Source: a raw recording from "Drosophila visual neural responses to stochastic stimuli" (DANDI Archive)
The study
The authors altered ion channel expression in single cell types of the fly motion-detection circuit and asked how the timing of these inputs relates to the speed tuning of motion detection. T4 (light edges) and T5 (dark edges) are direction-selective; Mi1 is an excitatory input to T4.

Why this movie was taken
It is one of many recordings from manipulated and control flies. This living female overexpresses the potassium channel slowpoke in Mi1; the imaged cells are T4 and T5 with GCaMP6f (brighter when calcium rises), by two-photon microscopy in the optic lobe. Left: fluorescence, fixed contrast. Right: change from each pixel's 25th percentile in the clip (dF/F, -100% black to +407.8% white). 195 frames cover 0 to 59.69 s, about 0.31 s apart, each averaging 4 raw frames (stated 13 Hz; the header's 3 Hz is taken as an error); only the first 780 of 12762 raw frames are used. The session included random gratings, but what was shown in this clip is not stored. No scale. Frames appear already motion-corrected: black margins and jumps are artefacts (160 raw frames were moved back, lost parts black), and stripes or uniform flicker are probably stray stimulus light.

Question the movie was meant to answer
How does T4/T5 calcium behave during visual stimulation in a fly with altered Mi1?

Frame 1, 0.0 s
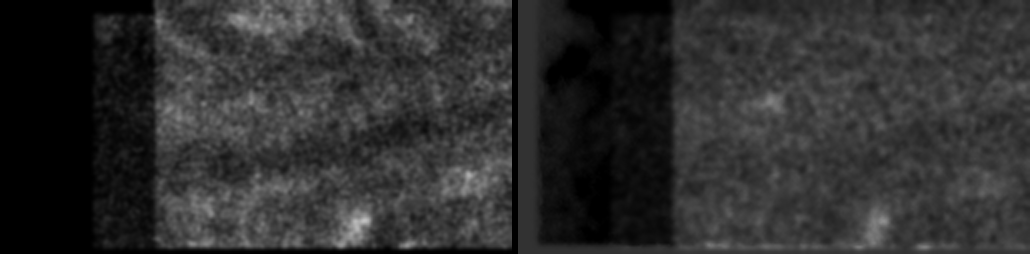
T4 and T5 neurons are the fly's first direction-selective cells for moving light and dark edges, respectively. In other work, their axons are shown to sort into four lobula plate layers, each tuned to one of four directions. The bright bands separated by a dim oblique strip are probably such axon-terminal neuropil, though this frame cannot assign layers or tell T4 from T5.

A T4 dendrite compares inputs from neighbouring points in the visual field that differ in timing, and Mi1 supplies one of the excitatory ones. Slowpoke is a calcium-activated potassium channel, so extra copies should help repolarise Mi1 and could shorten or weaken its signal to T4. T5 does not rely on Mi1 in this way, but its terminals mingle with those of T4. The experiment asks whether altered input timing shifts the speeds these cells prefer.

At this moment most of the neuropil is near its resting calcium level, with dF/F low and fairly even. The clearest exceptions are a small spot within the bright band above the dim strip and a larger patch at the lower edge, probably terminals with raised calcium. A single frame cannot show whether they are rising or decaying, or whether a stimulus drove them. The dark margin is a motion-correction gap, not silent tissue.

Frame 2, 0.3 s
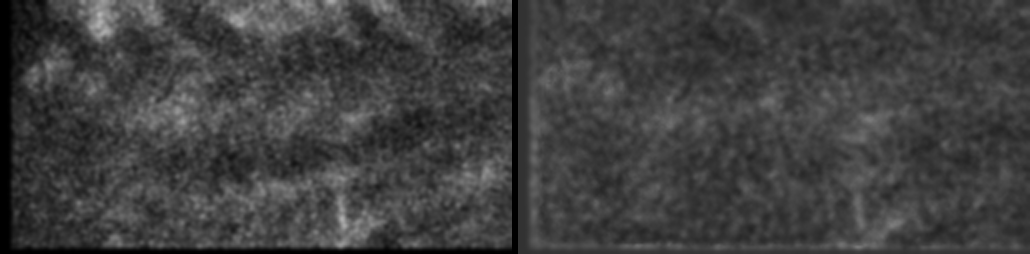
The T4 and T5 terminals show a faint lift shared across the neuropil, with dF/F about 26% on average, but no strong response. The newly visible tissue beside the old margin was restored by image registration and did not switch on: its dF/F is now about as low as that of its neighbours.

The small spot in the band above the dim strip has faded into its surroundings. The patch at the lower edge has weakened by about a third, and a thin, neurite-like process now stands out beside it, with a faint raised area above it near the dim strip. GCaMP6f can lose much of a small signal in about 0.3 s, so calcium clearance after brief activity is a reasonable reading. The bright structures above the bands line up in both frames, so sideways movement does not explain the change, although a small shift in depth could still bring a neurite in or out of view. A faint lift seen everywhere could be diffuse calcium or stray light. Nothing here yet reveals an effect of slowpoke in Mi1.

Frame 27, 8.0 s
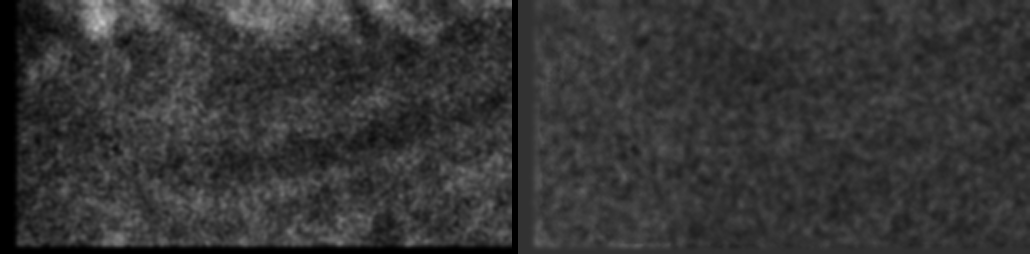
The T4 and T5 terminals settle into a quiet state: the activity-like signals of the first moment are largely gone by 1.5 s, and no clear response follows through 8.0 s. The neurite-like process and its neighbouring patch fade, along with the raised area near the dim strip, and the faint lift shared across the neuropil is gone within about 2 s. Because the main bands and the dim strip stay recognisable, falling calcium in a few processes is a reasonable explanation, although a small depth shift could also remove a thin neurite.

The brightest structures above the bands stay bright but show little dF/F, so they probably contain more indicator or more tissue rather than active terminals. In other work, T4 and T5 respond weakly without suitable motion, so this calm could reflect an ineffective or absent stimulus. It cannot be credited to slowpoke in Mi1, especially since T5 does not depend on Mi1.

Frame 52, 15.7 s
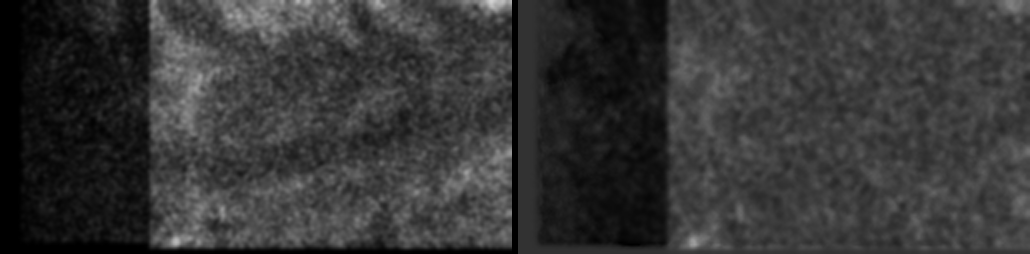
T4 and T5 terminals leave their quiet state, first at scattered sites and then in an orderly sequence that crosses both bands. Weak signals rise from about 8.6 s, and by 10.2 s two groups face each other across the dim strip; both are nearly gone by 10.8 s. From about 11.1 s calcium rises strongly at one end of the band below the strip and passes to neighbouring terminals until it reaches the opposite end near 13.8 s, strongest at 12.6 to 12.9 s. The upper band carries a parallel sequence, with an intense focus beside the strip at 11.7 s. Each site stays raised for only about 0.6 s. Some terminals at the far end were already weakly raised from 10.2 s.

The landmarks hold still, so calcium entry and clearance explain this better than movement; the dark margin is lost tissue. T4/T5 axons are known to be retinotopic, so an edge sweeping past probably drove successive visual positions. By 15.7 s one small spot at the lower edge remains, on a lift of nearly 30% that covers even the dim strip, perhaps stray light or diffuse calcium. Without controls, none of this reveals an effect of slowpoke.

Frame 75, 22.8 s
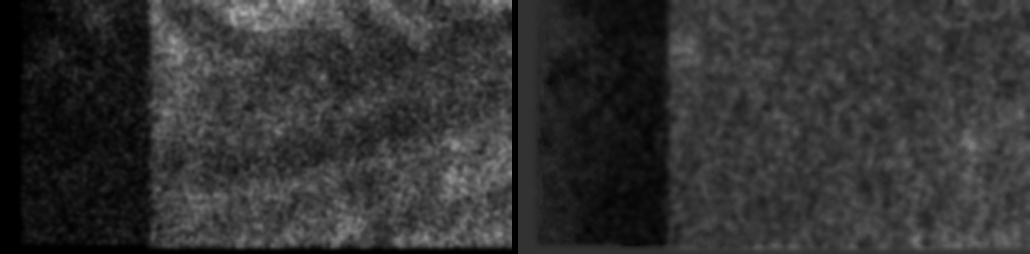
The T4 and T5 terminals show no new travelling sequence, only small local signals above a faint lift of about 20% shared by the whole neuropil. The spot at the lower edge fades by 16.9 s, but from 17.2 s an elongated group rises at and beside its site, reaching toward the dim strip, and stays weakly raised until about 20.3 s. A separate focus below the strip at 18.2 s is gone by 19.1 s, when another has appeared along the strip's lower border; that too is gone by 20.3 s. The brief signals probably reflect calcium entry into one or a few terminals, either spontaneous or driven by a weak stimulus.

A patch in the band above the strip is raised throughout, falling slowly from about 60% to 30%. GCaMP6f normally decays within a second, so this patch and the elongated group would need sustained or repeated calcium entry, although a small depth shift could contribute. The shared lift includes the dim strip and the tissue above the bands, so it may be stray light rather than terminal activity. The returning dark margin is registration loss, not silencing. Without stimulus timing, this interval says nothing about slowpoke in Mi1.

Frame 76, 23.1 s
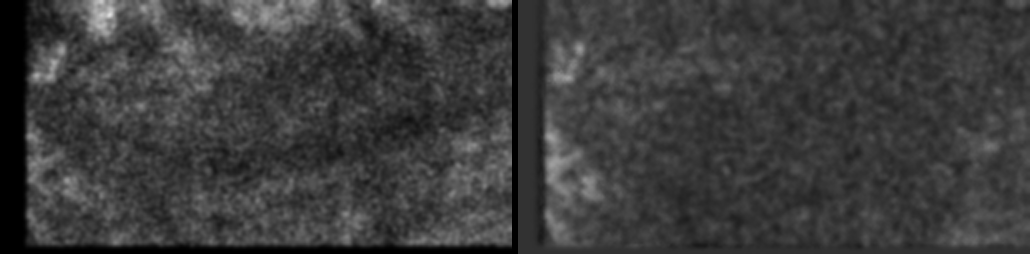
The T4 and T5 terminals are probably starting to respond at the border of the imaged neuropil, while the rest stay without strong signals. One small group lies beside the upper band; a larger, branched group lies below it, near the end of the dim strip. This tissue was lost to registration at 22.8 s, so its return is not activation, and the frames cannot show when its signal began.

Most of the recovered neuropil, including a very bright structure above the bands, has low dF/F, so recovery alone does not raise the signal everywhere. The lower border tissue is now about twice as raised as when it reappeared at 15.4 and 16.6 s, so local calcium entry explains it better than the baseline errors that repeated tissue loss can cause. The sequence of 11 to 14 s also began at this end, so another edge may be entering the visual field of these axons. One frame cannot show travel, and the small focus across the dim strip weakens meanwhile.

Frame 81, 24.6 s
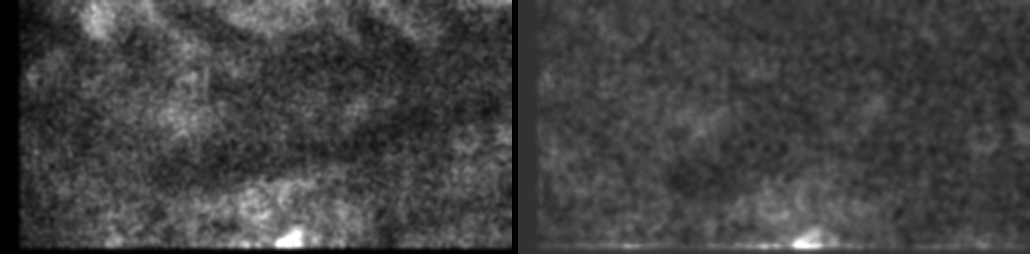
T4 and T5 terminals now respond one after another along the band below the dim strip, in the same direction as the sequence of 11 to 14 s. The branched group at the border weakens as neighbours along the lower edge rise at 23.4 s and peak sharply at 23.7 s. Activity then moves to terminals farther along the band at 24.0 and 24.3 s, reaching a bright focus near the middle of the lower edge by 24.6 s. Each group dims within roughly 0.3 to 0.6 s, consistent with brief calcium entry and GCaMP6f decay.

The landmarks hold still during the later steps, so this is not tissue sliding past, although registration loss probably inflates dF/F in the thin line at the very edge. Calcium need not pass between cells: a moving edge crossing the retinotopic map would recruit neighbouring axons in turn. The upper band rises only weakly, although it answered strongly when activity travelled this way before. Direction preference alone therefore does not explain the difference; a change from a light to a dark edge, or in contrast, could. The speed of the sequence cannot be tied to slowpoke without stimulus timing and controls.

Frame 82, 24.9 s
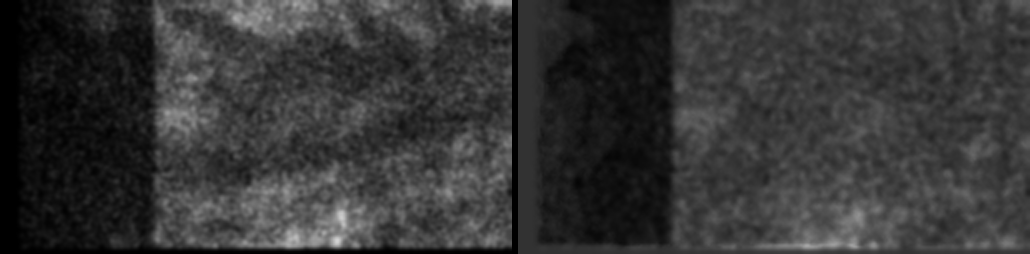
The T4 and T5 terminals along the band below the dim strip are past the sharp peak of this sequence, though the activity has not ended. The intense focus at the middle of the lower edge dims to a modest glow within 0.3 s, and a smaller, weaker focus stands out just beyond it, in the direction the activity was already moving. Calcium is probably clearing from the first terminals while their neighbours are recruited, as expected if an edge is still crossing the retinotopic map. Because the old focus touched the image border, a small shift could account for some of its dimming.

The upper band still shows only faint dF/F, so it has not joined in. The broad darkening on the side where the sequence began is registration loss, not inhibition, so calcium there cannot be read now. The weaker focus could reflect fewer responding terminals or a fading drive, and neither points to slowpoke in Mi1.

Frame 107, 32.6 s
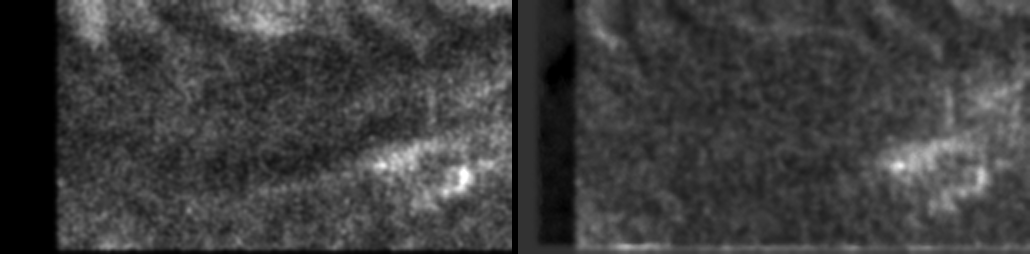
The T4 and T5 terminals finish one sequence, fall nearly silent, then respond strongly again. At 25.2 s a bright focus takes over farther along the band below the dim strip, and by about 25.8 s activity reaches the end of the band, which supports an edge crossing the retinotopic map in about 2.5 s. A beaded row of terminals in that far part stays raised until about 28 s, with a brief group at the starting end near 27.1 s, so some terminals need further calcium entry after the edge has passed. By 30.2 s one small focus is left, and at 31.4 s nearly all terminals are near rest.

From about 32.0 s calcium rises at the far end of both bands, more strongly in the upper one at 32.3 s. By 32.6 s the upper group is weaker, while an intense, ring-like group and a bright row beside it stand out below the strip. An effective stimulus probably reached these terminals within about 0.6 s. The tissue shifts a little here, as the streaks around the bright structures above suggest, but the rise began before the shift was large. The signal does not separate T4 from T5, so slowpoke's effect stays unresolved.

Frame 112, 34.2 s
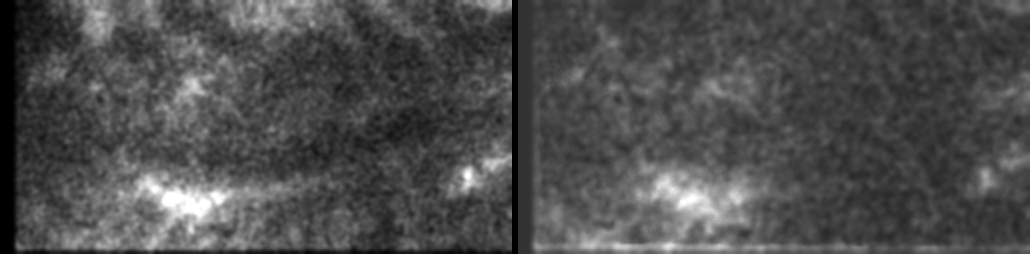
T4 and T5 terminals below the dim strip fire in a strong sequence that runs opposite to those at 11 to 14 and 23 to 26 s. From the ring-like group, raised calcium spreads along the strip's lower border, peaks in a compact cluster at 33.5 to 33.8 s, and is farther along but weaker by 34.2 s. Terminals left behind return close to rest within about 0.3 to 0.6 s, and activity travels much farther than the tissue moves, so neighbours are being recruited in turn, probably by an edge crossing the retinotopic map the other way.

Near the starting site, terminals rise again from 33.5 s, as a second edge of a grating might cause. The upper band also rises, weakly, at positions that follow the lower sequence.

The lower band has now carried sequences both ways. In other work each T4/T5 subtype prefers one direction and fills its own layer, so this band may mix differently tuned layers in the imaged plane, or its terminals may also respond, less strongly, to the opposite direction. Slowpoke's effect remains untestable here.

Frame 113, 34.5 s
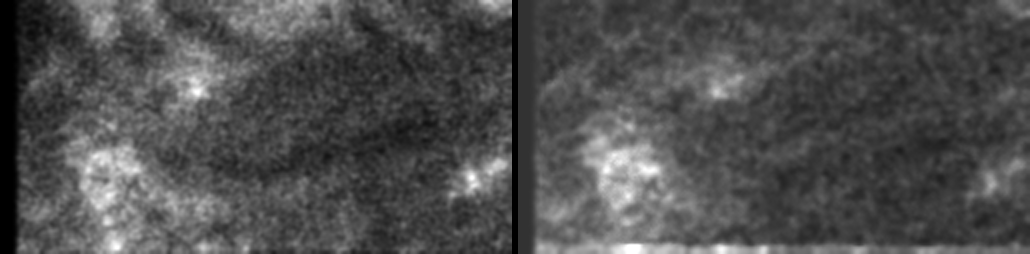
The T4 and T5 terminals below the dim strip pass the response on again in the same direction, so the sequence was not dying out at 34.2 s. The elongated cluster drops close to rest within 0.3 s, while a broad, mottled group near the end of the strip rises strongly. The group near the starting site stays in place, so calcium has risen in new terminals; the old cluster has not simply shifted. An edge moving on across the retinotopic map would probably do this, with the mottling reflecting many small boutons at different calcium levels.

In the upper band, a focus across the strip brightens too, perhaps from axons viewing a similar position but tuned differently. The group near the starting site does not advance, so the second-edge idea gains no support yet. The bright line along the lower border is probably registration loss. The speed of recruitment still cannot be tied to slowpoke.

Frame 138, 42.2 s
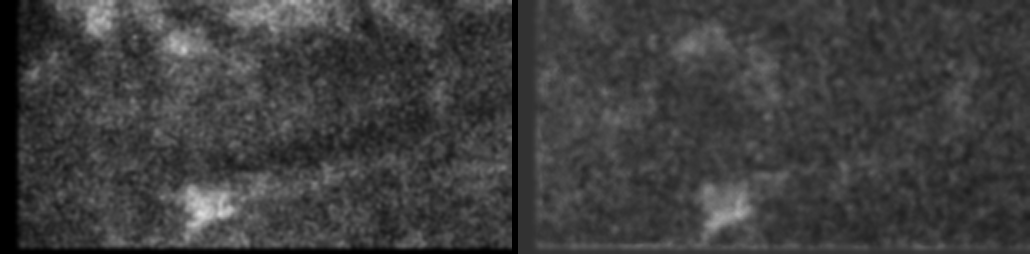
The T4 and T5 terminals end the travelling sequence and shift to activity that stays in one place. At 34.8 s the mottled group spreads out to the tissue border, where the sequence leaves the imaged field, and it fades over the next second. The group near the starting site lasts longer, strengthening again near 36 and 37 s and fading where it is by about 39.7 s, which weakens my second-edge idea because it never advanced.

Meanwhile, a compact cluster below the dim strip rises again by 35.4 s, after clearing most of the calcium it gained as the sequence passed. It stays raised, with peaks near 40.3 and 42.2 s, and lies where a group was weakly raised at 17 to 20 s. One brief calcium pulse would not last over 6 s with GCaMP6f, so these terminals need sustained or repeated calcium entry. A slow or local pattern in one part of the visual field, or a few tonically active neurons, could provide it. A small depth shift might contribute, although the landmarks hold. The upper band shows faint rises and one brief focus near the far end at 41.9 s. Persistence in a few terminals cannot be assigned to slowpoke in Mi1.

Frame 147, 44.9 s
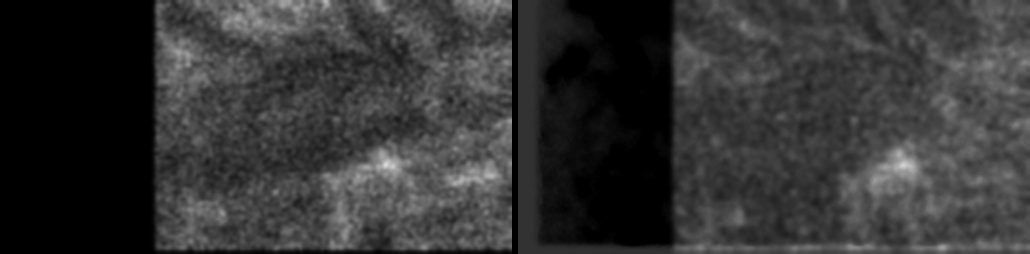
The persistently active T4/T5 terminals below the dim strip finally lose their drive, and a new response begins at the far end of both bands. The cluster is still bright at 42.5 s, has lost about half its dF/F by 43.1 s and leaves only a faint remnant by 43.7 to 44.3 s. The landmarks hold meanwhile, so calcium is probably clearing rather than tissue moving away. This fall, over about 1.2 s, is slower than after the travelling sequences, as if input tapered off or the terminals stopped at different times. The weak upper-band patch outlasts it.

A faint focus at the far border at 44.3 s is followed at 44.6 s by broad groups at that end of both the upper and lower bands. By 44.9 s a mottled cluster has risen farther along the strip's lower border, the same order in which the sequence of 32 s began. An edge has therefore probably started across the retinotopic map. The large registration gap and streaked upper tissue at 44.9 s show that the brain moved, which may distort the dF/F, but the rise at 44.6 s came before the full gap. The gap hides neuropil rather than silencing it, and slowpoke's effect remains unresolved.

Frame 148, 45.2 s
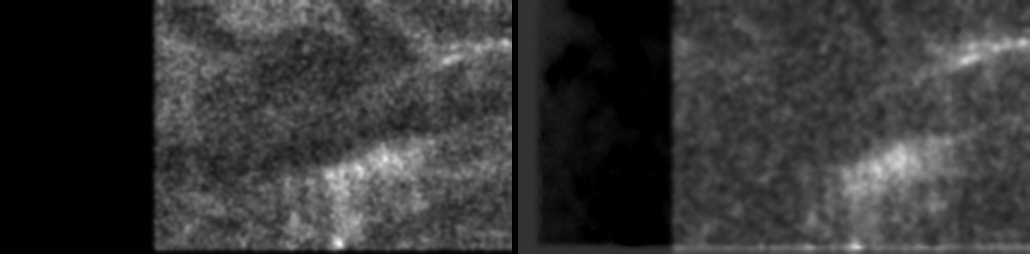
The T4/T5 terminals along the lower border of the dim strip stay raised and involve more of the neuropil, but the tissue is moving, so exact positions are uncertain. The compact cluster of 44.9 s becomes an elongated, mottled group reaching both ways along the border, with a modest gain in dF/F. Its brightest part has hardly advanced, so this step alone does not resemble the earlier sequences, although the groups of 44.6 s lay farther back along the same path.

Across the strip a thin, bright process appears, while a bright segment farther along the lower band disappears. The altered tissue above the bands suggests a different plane or position, so the process may partly be a neurite brought into pixels that are normally dim, which would inflate dF/F. However, the upper band was already raised at that end at 44.6 s, and its signal has moved the same way since. Calcium entry in upper-band axons, seen through some displacement, is therefore the better reading. The timing cannot inform slowpoke's effect.

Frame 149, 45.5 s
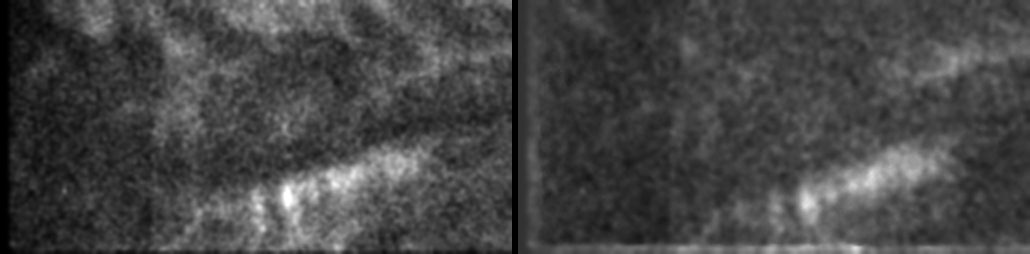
The T4/T5 terminals along the lower border of the dim strip remain strongly active, and recruitment is now clear because the brain has largely returned to register. Recovered tissue beyond the old gap has low dF/F, and familiar bright structures above the bands are back, yet the row of raised terminals persists and its brightest part has moved well along the border, much farther than the tissue shifted. It resolves into separate bright spots toward the leading side, probably individual boutons or small groups of them, with fine branches below. Neighbouring terminals are therefore being recruited in the direction taken at 32 to 34 s, as an edge crossing the retinotopic map would do, although tissue movement makes the speed of this step unreliable.

The signal across the strip becomes more diffuse and also moves on the same way. Its thin outline at 45.2 s probably owed something to displacement, but its persistence in register supports calcium in the upper-band axons. Slowpoke's effect stays unresolved.

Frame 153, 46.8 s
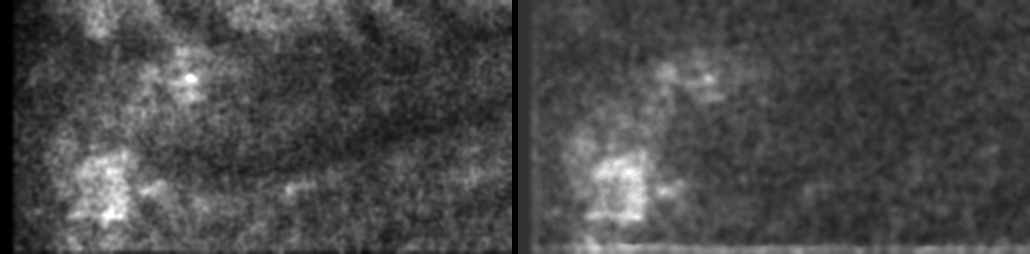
T4 and T5 terminals below the dim strip are recruited in a clear one-way sequence toward the end of the strip, the same way as at 33 to 34 s. The elongated row loses its trailing side by 45.8 s as its leading boutons brighten. A compact group takes over at 46.2 s, and branched terminals beyond it peak at 46.5 s. By 46.8 s activity reaches a ring-like group near the tissue border, leaving only small remnants behind. The landmarks hold, so successive calcium entry and clearance in neighbouring axons, probably driven by an edge crossing the retinotopic map, explain this better than drift.

Across the strip, weaker signals shift the same way and sharpen into two small foci by 46.8 s. Those axons may view nearby positions but respond less to this direction.

The sequence began with the groups at the far end of both bands at 44.6 s, so it has taken a little over 2 s to cross the imaged neuropil, much as the one at 32 to 34 s did. That similarity points to a repeated stimulus speed, but it cannot be linked to slowpoke without stimulus timing and controls.

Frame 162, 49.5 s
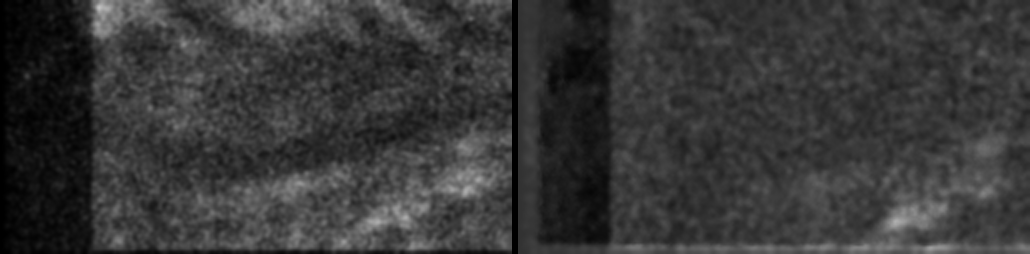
The T4 and T5 terminals finish the one-way sequence, and calcium then rises at the opposite end of the band below the dim strip. At 47.1 s the sequence runs out at the tissue border, where the end of the upper band is now the strongest site and the ring-like group below it has fallen by about half. The ring-like group then recovers weakly on its trailing side at 47.7 to 48.0 s and is near rest by 48.6 s. This brief second rise suggests renewed calcium entry into some of the same terminals, although a small shift in plane could contribute. The earlier upper-band foci also fade, apart from a weak return at 48.0 s.

At the other end, a small focus appears at 48.0 s, followed by a group nearer the lower edge, which strengthens by 49.2 s and is elongated at 49.5 s as the first focus weakens without disappearing. A stimulus has probably reached another part of the retinotopic map, perhaps as a new edge, but no clear travel along the band is visible yet. These terminals rose before the registration gap appeared, so that jump did not create their onset; the gap hides the former site rather than silencing it.

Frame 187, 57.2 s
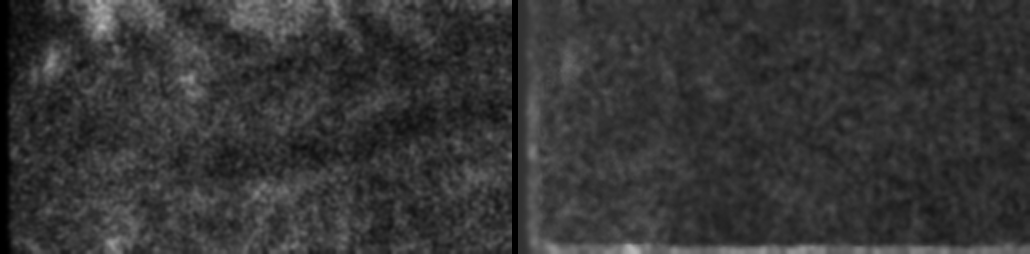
The T4 and T5 terminals finish a local response and return to rest. By 50.8 s the group near the lower edge is almost back to baseline, while a compact cluster at that end of the band, against the strip's border, is still clearly raised. It lies at or beside the small focus of 48.0 s, which weakened but never cleared, so calcium has probably kept entering some of the same terminals for about 3 s rather than passing to new ones. Because the registration gap also widened, a plane shift could contribute. My idea of a new edge at 49.5 s gains little support, since no sequence travels along the band.

By 52.0 s the cluster is nearly gone, and only weak signals flicker there at 53.5 s and at the lower edge at 54.8 s. The recovered tissue is quiet too, so the gap hid no lasting response, and the shared lift has gone as well. These cells probably lack effective motion input now. The same neuropil responded strongly earlier, so this silence is not a fixed block by slowpoke in Mi1, though T5 could have carried those responses.

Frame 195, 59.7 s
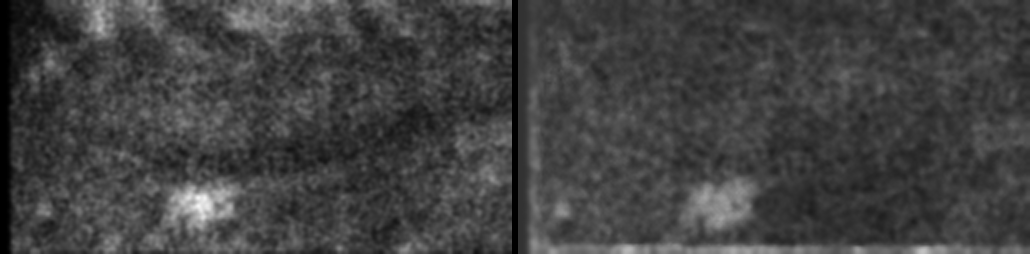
A compact group of T4/T5 terminals below the dim strip leaves rest and responds strongly in place, while much of the neuropil rises weakly with it. The group is at most faintly raised at 58.2 s, clear by 58.5 s, brighter at 58.8 s and most intense at 59.1 to 59.4 s, then loses much of its signal by 59.7 s. GCaMP6f rises faster than this, so the climb of nearly 1 s probably reflects growing or repeated calcium entry, and the drop suggests that input ended while calcium was being cleared. The group overlaps or adjoins the cluster that stayed raised at 35 to 43 s, so this may be a site with strong drive. The tissue shifts slightly at 59.4 s, but the rise began earlier, in register.

The weak rise averages about 40% across both bands and is smaller in the tissue above them, with patches in the upper band at 58.8 to 59.1 s and near the far end of the strip at 59.4 s. No group passes activity along, so no crossing edge is seen, but the shared rise suggests a common visual drive more than spontaneous firing of one group. The silence at 57.2 s was only a pause, but this slow rise cannot be attributed to slowpoke in Mi1 without stimulus timing, T4/T5 separation and control flies.

